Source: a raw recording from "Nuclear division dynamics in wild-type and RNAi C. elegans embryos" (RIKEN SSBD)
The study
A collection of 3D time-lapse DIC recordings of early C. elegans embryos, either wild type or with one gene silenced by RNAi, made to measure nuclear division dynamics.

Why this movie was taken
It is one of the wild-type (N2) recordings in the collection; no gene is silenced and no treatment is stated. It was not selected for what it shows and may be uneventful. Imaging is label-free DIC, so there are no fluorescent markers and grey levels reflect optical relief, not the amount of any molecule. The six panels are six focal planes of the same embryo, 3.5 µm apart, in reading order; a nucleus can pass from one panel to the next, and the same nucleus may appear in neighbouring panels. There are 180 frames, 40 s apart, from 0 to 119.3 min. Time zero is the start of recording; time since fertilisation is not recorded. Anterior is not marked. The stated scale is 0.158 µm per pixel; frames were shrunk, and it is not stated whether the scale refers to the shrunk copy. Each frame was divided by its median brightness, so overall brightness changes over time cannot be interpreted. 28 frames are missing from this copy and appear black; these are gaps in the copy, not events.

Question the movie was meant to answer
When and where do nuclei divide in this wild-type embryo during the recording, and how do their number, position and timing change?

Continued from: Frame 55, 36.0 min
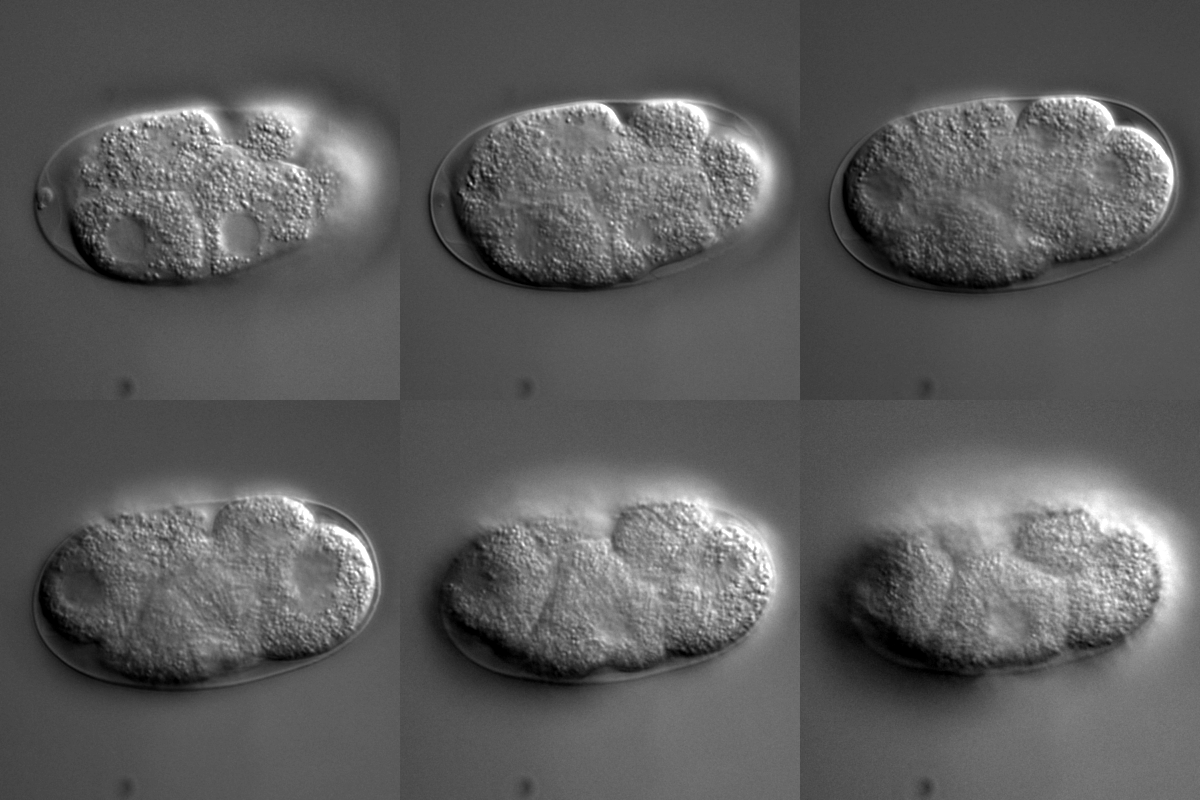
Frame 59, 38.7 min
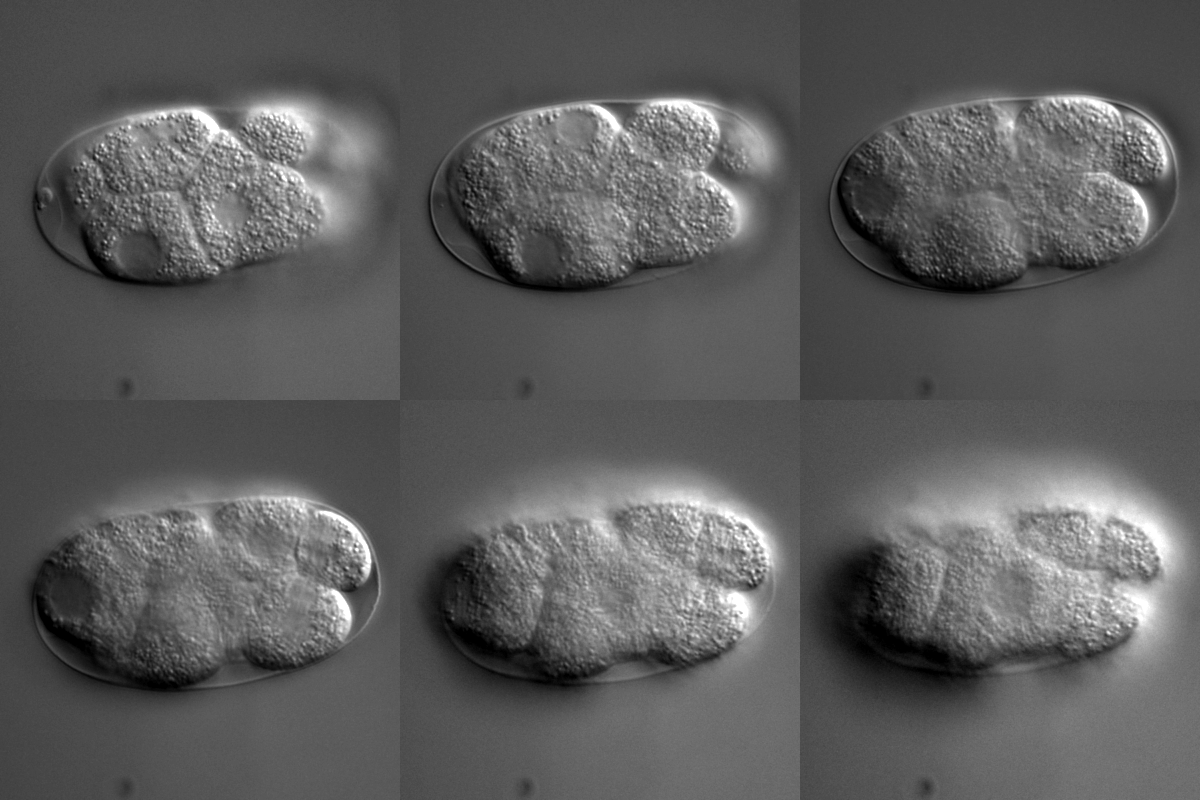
P2 has divided, completing this round with eight cells: four AB granddaughters, MS, E, C and P3. P2's nuclear zone could still be made out at 36.7 min and was diffuse by 37.3 min, consistent with mitotic entry. By 38.7 min a deep posterior cleft and a new boundary separate two daughters in the middle and deep planes. The larger lies on the dorsal flank and is probably C; the smaller, against E, is probably P3. That placement supports the earlier axes. In other work, P2 reverses its polarity, needing MES-1 and SRC-1, so the germline daughter forms beside E.

The order was AB daughters, EMS, then P2, with P2 splitting roughly two to three minutes after EMS, so the lag inherited from P1 persists.

MS and E have rebuilt their nuclei, MS's now clear near the ventral surface. ABpr has shifted ventrally toward the MS-E cleft. Its nucleus is less crisp, from depth or approaching prophase, but remains visible, as do those of ABar and ABal.

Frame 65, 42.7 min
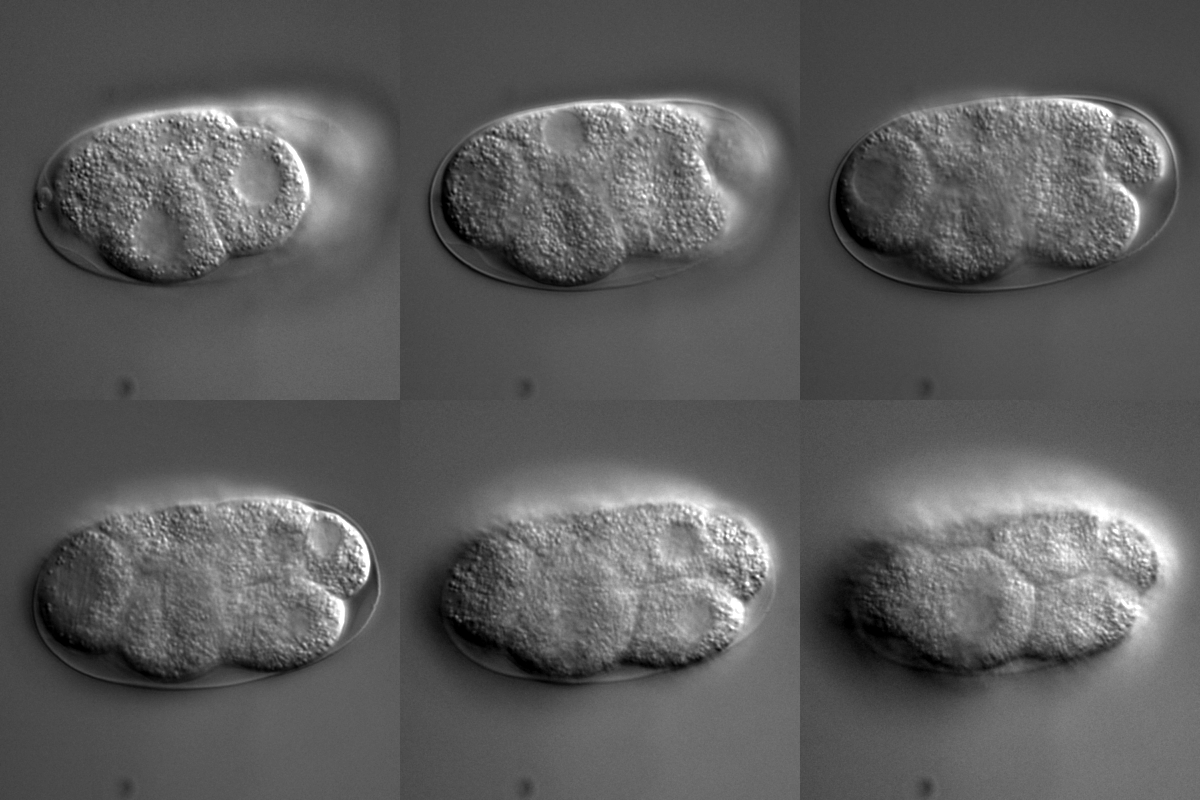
The embryo has stayed at eight cells, using this interval to rebuild nuclei and repack its cells. P2's daughters had both re-formed nuclei by 41.3 min: P3's is small and lies at the ventral-posterior tip, C's on the dorsal-posterior side in the deeper planes. E's nucleus is also distinct in the deeper planes, beside P3.

The largest movement was ABpr's. It continued its ventral shift, spreading ventrally and posteriorly in the shallowest plane and taking its nucleus with it, while E disappeared from that plane. The ventral groove between MS and E also closed there. ABpr has therefore spread over the shallow side of E, leaving E and C exposed mainly in the deeper planes. Adhesion and cortical tension acting within the shell probably drove this repacking as the cells relaxed after division. MS's nucleus has stayed close to the ventral surface.

The AB nuclei have enlarged, consistent with continued import. ABpr's hazier nucleus at 38.7 min therefore probably reflected depth, not prophase. ABal and ABpl now have rounder, clearer borders, perhaps from stiffening before mitosis, but no AB nucleus has visibly broken down.

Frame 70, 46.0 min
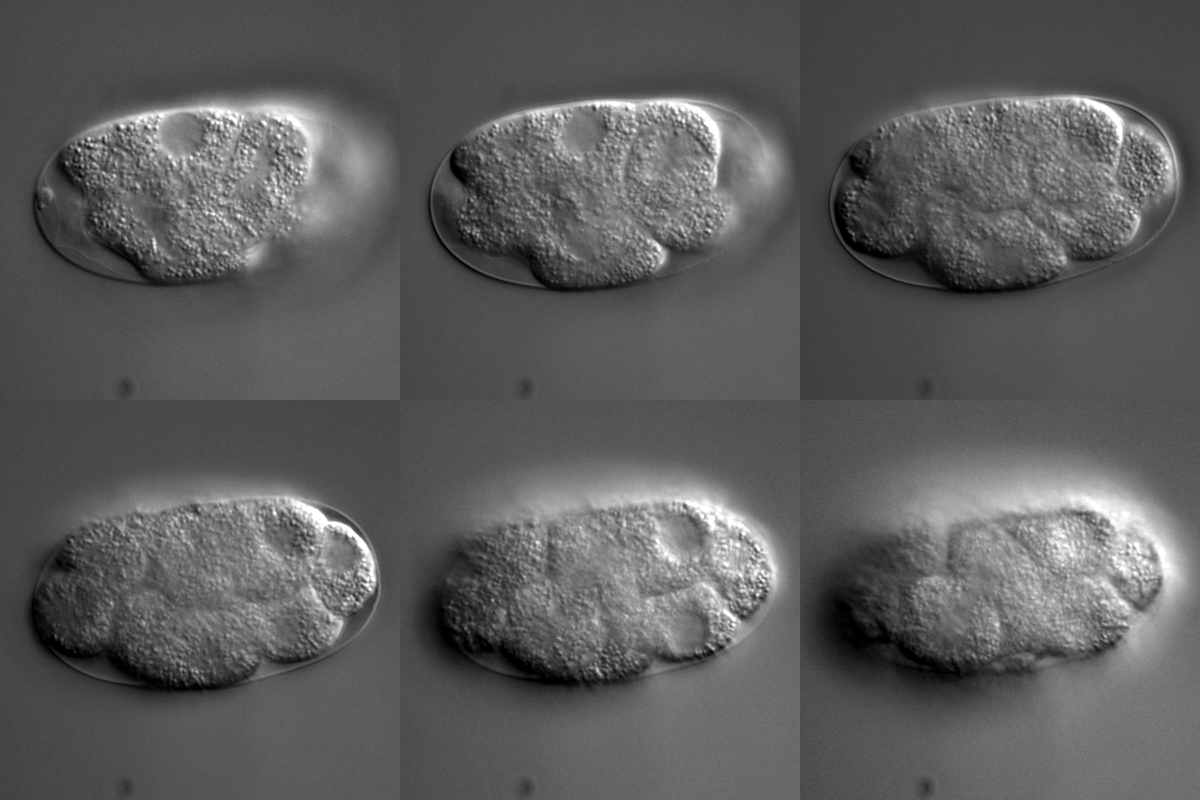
The four AB granddaughters have entered mitosis almost together and are dividing, taking the embryo from eight cells toward twelve. ABar and ABpr still had round nuclei at 43.3 min; these grew hazy at 44.0 min and became stretched granule-poor zones by 44.7 min, consistent with envelope breakdown and spindle formation. ABal and ABpl blurred in the same window, supporting the idea that they had rounded for mitosis.

By 46.0 min a deep anterior notch cuts into ABal, ABpl's former territory is crossed by new boundaries, and a rounded AB-derived cell bulges dorsally through the middle planes. Daughter nuclei are still indistinct, so I cannot confirm that every furrow has closed or identify each daughter.

MS, E, C and P3 keep intact nuclei, so the AB lineage retains its lead. About 14 min separate this AB division from the last, against roughly 12 before. MS's nucleus has moved into the shallowest plane, probably carried by the shifting AB cells.

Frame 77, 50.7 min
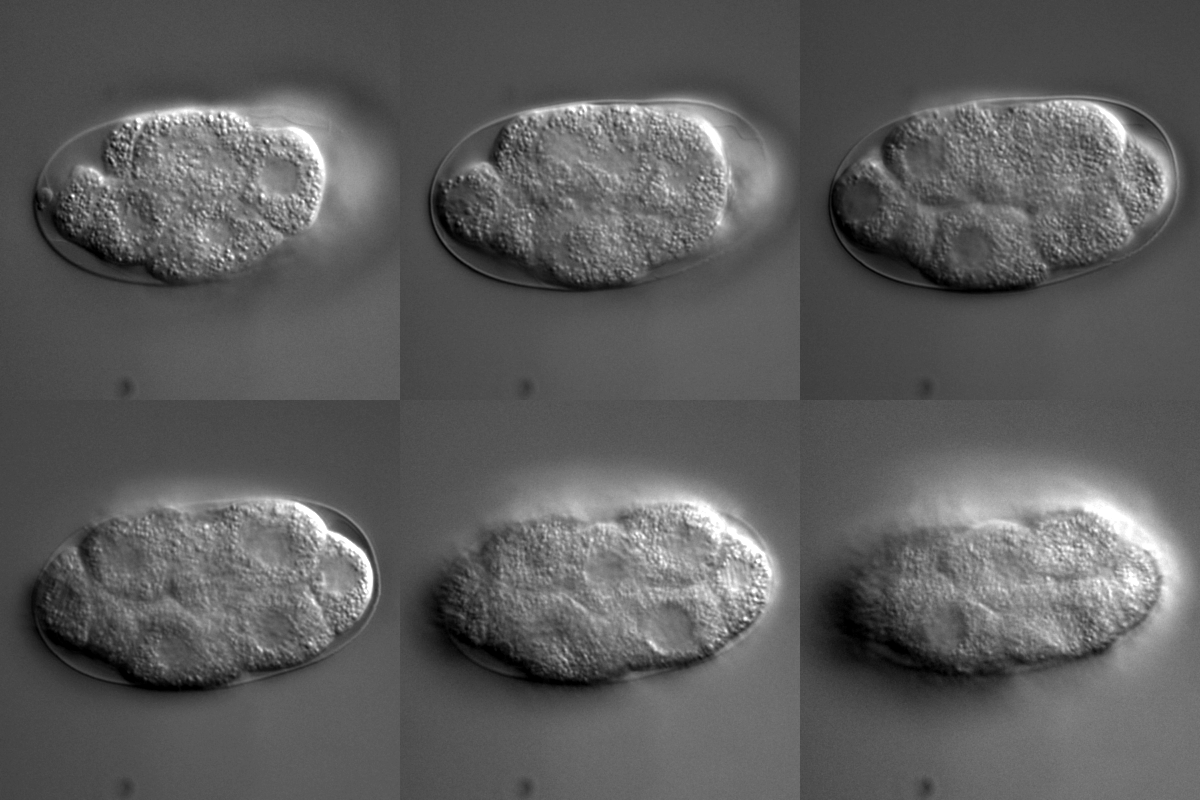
The AB lineage has finished its third round of division, while MS has probably just entered mitosis, so the embryo now has about twelve cells. Nuclei were emerging in AB daughters by 48.0 min. They were round by 49.3 min in the anterior-tip, anterior-ventral and dorsal cells, and one stands out posteriorly in the shallowest plane at 50.7 min. Not all eight can be followed, but no furrow remains visibly open. The rounded daughters in the deepest plane have flattened against their neighbours, probably as mitotic cortical tension relaxed.

MS kept a distinct nucleus until 49.3 min; by 50.7 min it was a broad, ill-defined granule-poor zone, consistent with envelope breakdown. E's nucleus has also become hazier, perhaps nearing mitosis or shifting shallower. C and P3 retain nuclei. MS thus trails the AB cells by about 6 min, against roughly 3–4 min for EMS, so the gap between lineages is widening. In other work, lineage-specific cell-cycle control produces this progressive desynchronisation.

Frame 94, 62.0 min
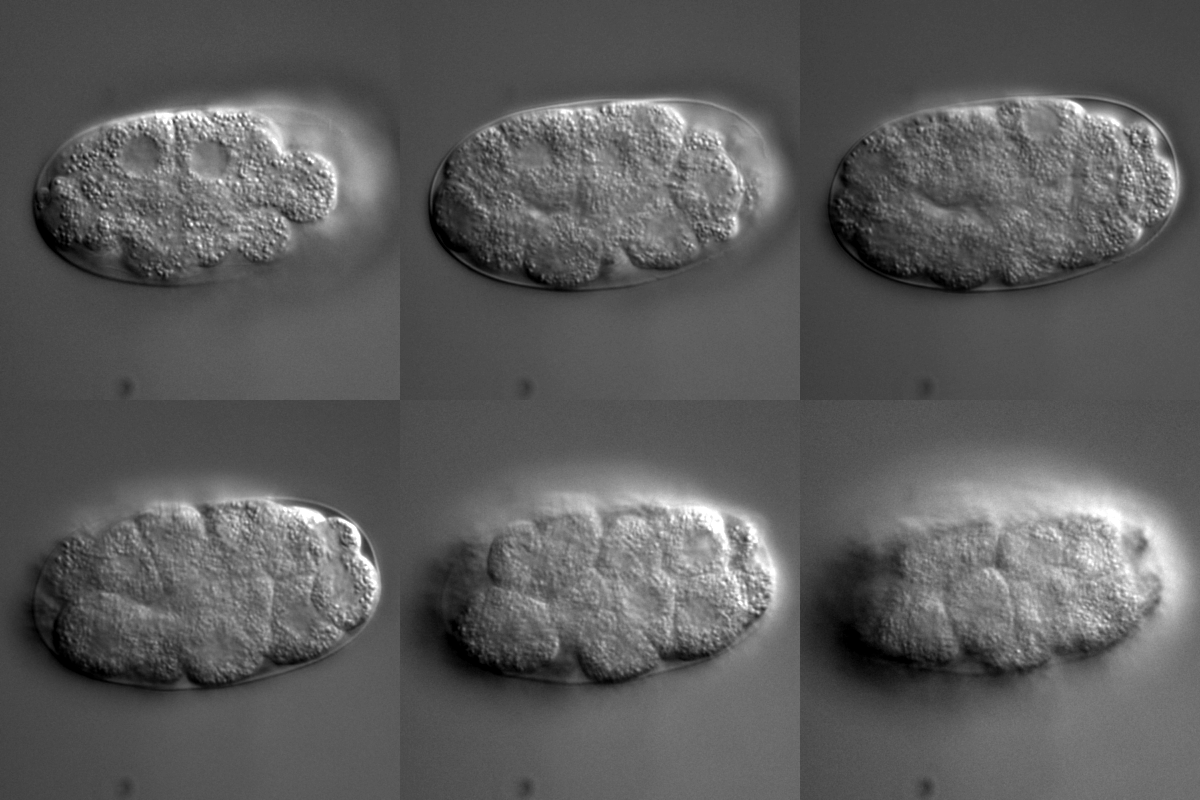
MS, E and C have divided in turn, P3 is now dividing, and the AB cells have entered their fourth division round, taking the embryo from about twelve cells toward 24. MS's two daughters, probably MSa and MSp, had neighbouring nuclei near the ventral surface in the shallowest plane by 52.7-53.3 min. E's nucleus was stretched into a granule-poor zone by 51.3-52.0 min, and by 52.7 min clefts had opened on the ventral-posterior side, so E trailed MS by only about 1-2 min. C, on the dorsal-posterior side, kept its nucleus until about 54 min, was stretched at 54.7 min, and a dorsal cleft had opened in the deep planes by 56.0 min.

AB nuclei were still crisp at the anterior tip and in dorsal cells at 58.0-59.3 min. They vanished by 60.7-62.0 min, when new boundaries divided the deep planes into smaller, rounded cells, consistent with near-synchronous mitosis about 16 min after the last AB round. The two probable MS daughters stay round and intact, as do both E daughters, so the lineages now run on separate clocks. At the posterior tip, P3's nucleus, large at 59.3 min, has been lost, and the cell is pinching into a small ventral part and a larger part, the expected P4 and D. In other work, E, C and P3 likewise lag AB, giving 24 cells before gastrulation (PMC10949086).

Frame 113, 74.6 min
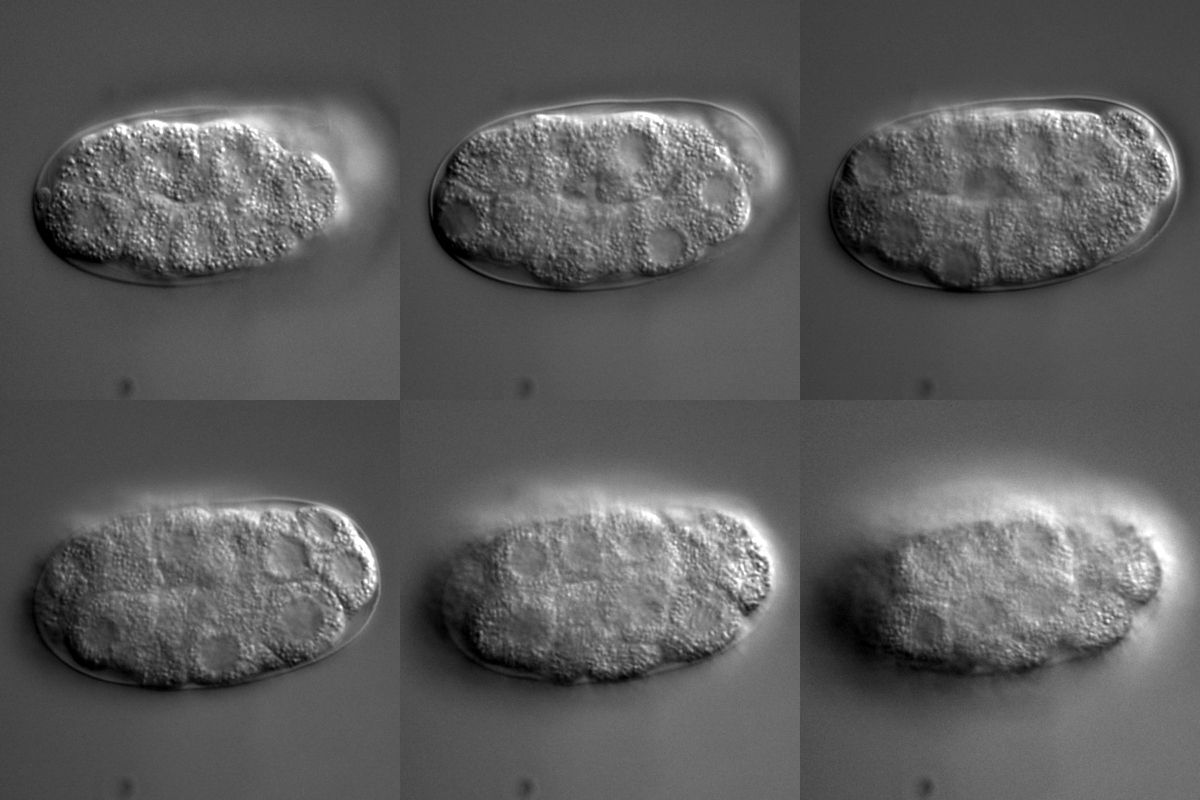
The AB cells have completed their fourth division round and are back in interphase, while the two probable MS daughters have entered mitosis, taking the embryo to roughly 26 cells. P3 finished dividing first: by 63.3 min two small cells lay at the posterior tip, probably P4 ventrally and D beside it, with D's nucleus crisp by 65 min. By 66.0 min round nuclei had returned at the anterior tip, along the dorsal side and throughout the deeper planes, and the deep rounded cells had flattened together. Those AB nuclei I can follow remain intact at 74.6 min.

The two ventral nuclei in the shallowest plane stayed intact until 68-69 min and were gone by 70.6 min, when a cleft opened between their cells. New surface lobes by 72.6 min suggest both were dividing, about 8-10 min behind AB. Their ventral position just anterior to the E cells, and the 18-20 min since MS itself divided, fit MSa and MSp.

Both E daughters, probably Ea anteriorly and Ep posteriorly, kept large intact nuclei. Ea's nucleus has moved inward from the ventral side by about a tenth of the egg's width since 65 min and also one plane shallower. In other work, Ea and Ep begin strong apical contractions about 18 min after birth, as neighbouring MS cells leave mitosis (PMC3583717), so this may be the first sign of gastrulation.

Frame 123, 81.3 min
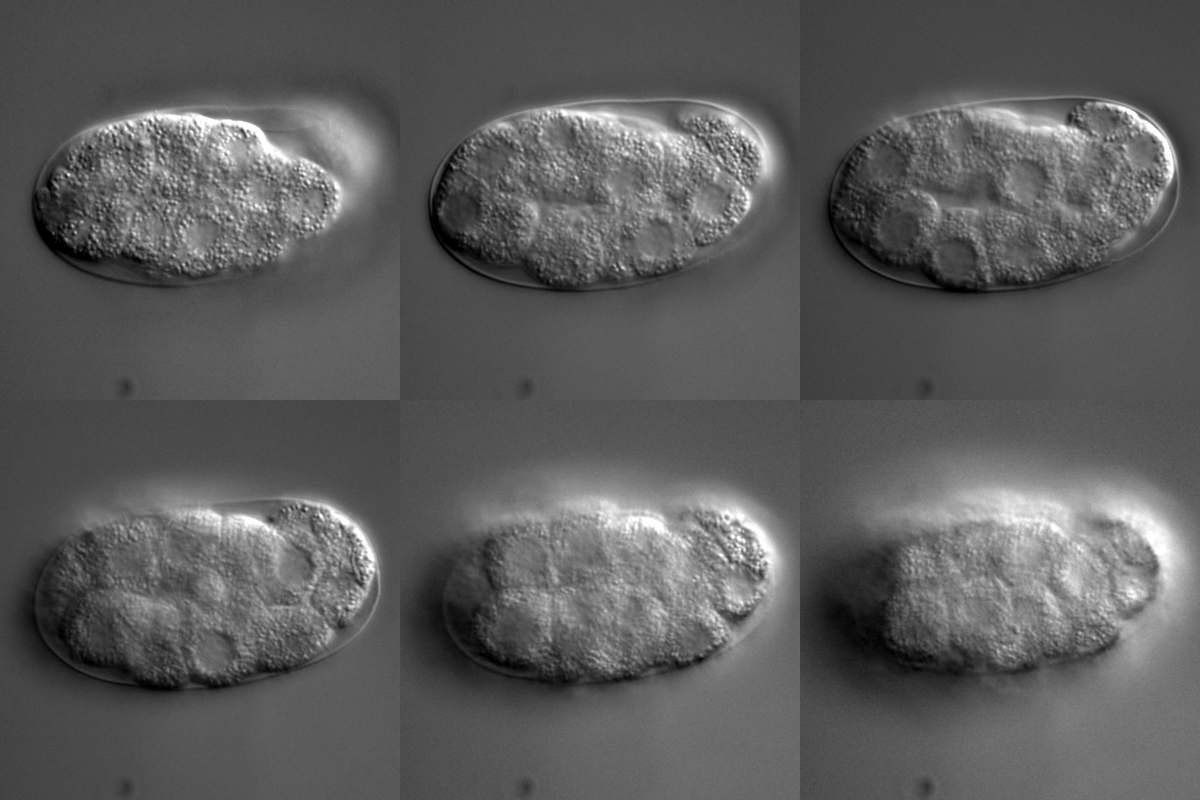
The embryo is beginning gastrulation: the two gut precursors are probably sinking inward from the ventral surface, while some deeper AB cells are starting their fifth division round. Ea's large nucleus moved inward, first quickly by 76.0 min and then slowly, by about a sixth of the egg's width, and by 81.3 min was sharpest one plane deeper. Ep's nucleus, just posterior and deeper, moved inward less. Over the same period the ventral-posterior flank sank away from the eggshell, leaving a notch beside the small posterior cells, probably P4 and D, and a narrow space, probably the blastocoel, widened between the central cells.

In other work, Ea and Ep ingress ventrally from the 26-cell stage by apical actomyosin contraction, and MS cells, P4 and a D daughter extend over them (PMC3583717). Place, time and cell identity all fit here, though no myosin is visible and their outer surfaces are not yet seen to be covered.

A dorsal-posterior nucleus, probably of a C daughter, was lost at 76-78 min, about 22 min after C divided. Deep anterior cells rounded from about 78-80 min and their nuclei became hazy by 81.3 min, roughly 19 min after the last AB mitoses. Middle-plane AB nuclei remain intact. Nuclei have reappeared in the shallowest plane, consistent with the MS daughters having finished dividing.

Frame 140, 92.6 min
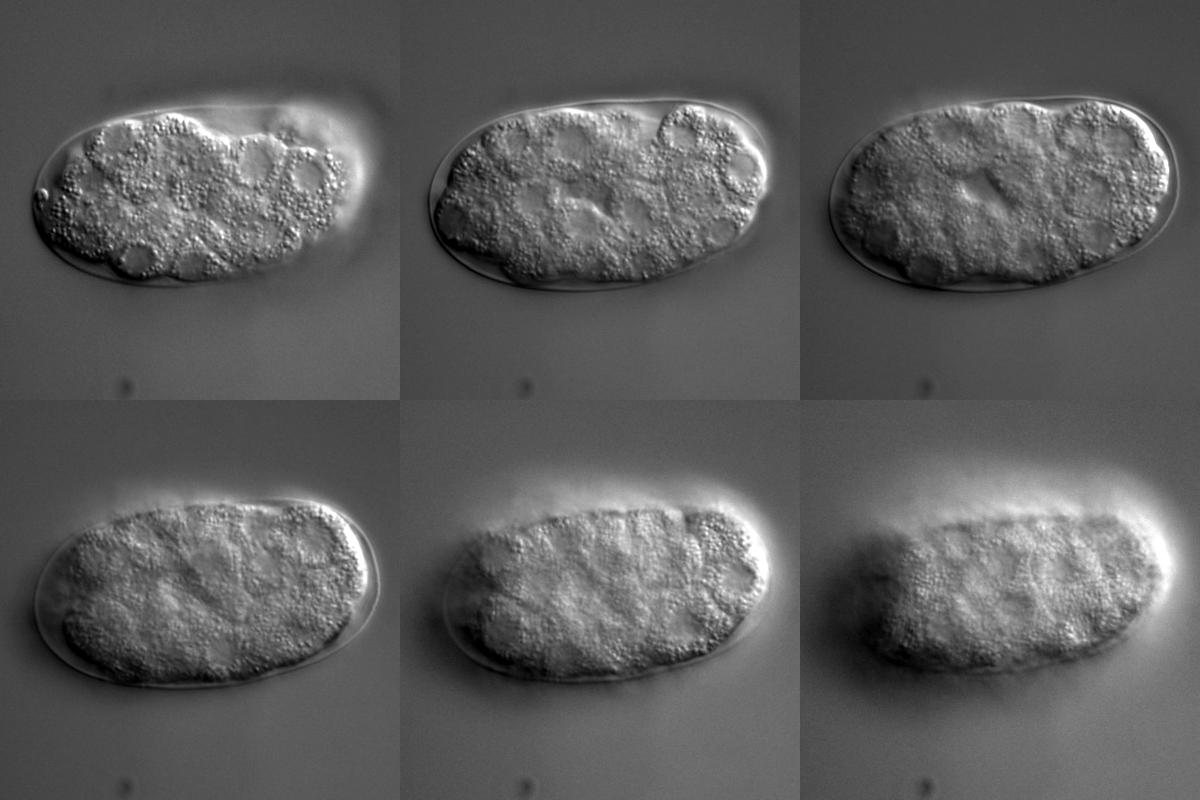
The AB lineage has passed through most of its fifth division round and the E daughters have now divided too, taking the embryo from about 28 cells toward the mid-40s, a total I infer because not every nucleus can be followed. The deep anterior cells led. Anterior and dorsal AB nuclei of the middle planes were intact at 83.3 min but mostly lost by 85-86 min, when rounded daughters already crowded the deep planes. Small nuclei were visible dorsally by 88.6 min and are crisp by 92.6 min. This AB cycle took roughly 21-24 min, longer than the last.

The two probable E nuclei outlasted this wave. Ea's had reached the middle of the egg by 88.0 min and lost its outline between 88.6 and 90.0 min; Ep's, just posterior, followed by about 91.3 min. Their cycle therefore took about 38-40 min, nearly twice AB's. In other work, the E daughters are the first cells to acquire a G2 phase (PMC9641140), and the pause accompanies their move inside. The central position at mitosis supports ingression.

Cells have filled much of the ventral-posterior notch in the middle and deep planes, which fits neighbours closing over the E cells, although crowding by new daughters could also contribute. The probable blastocoel shrank during the divisions, then reopened as an irregular cleft.

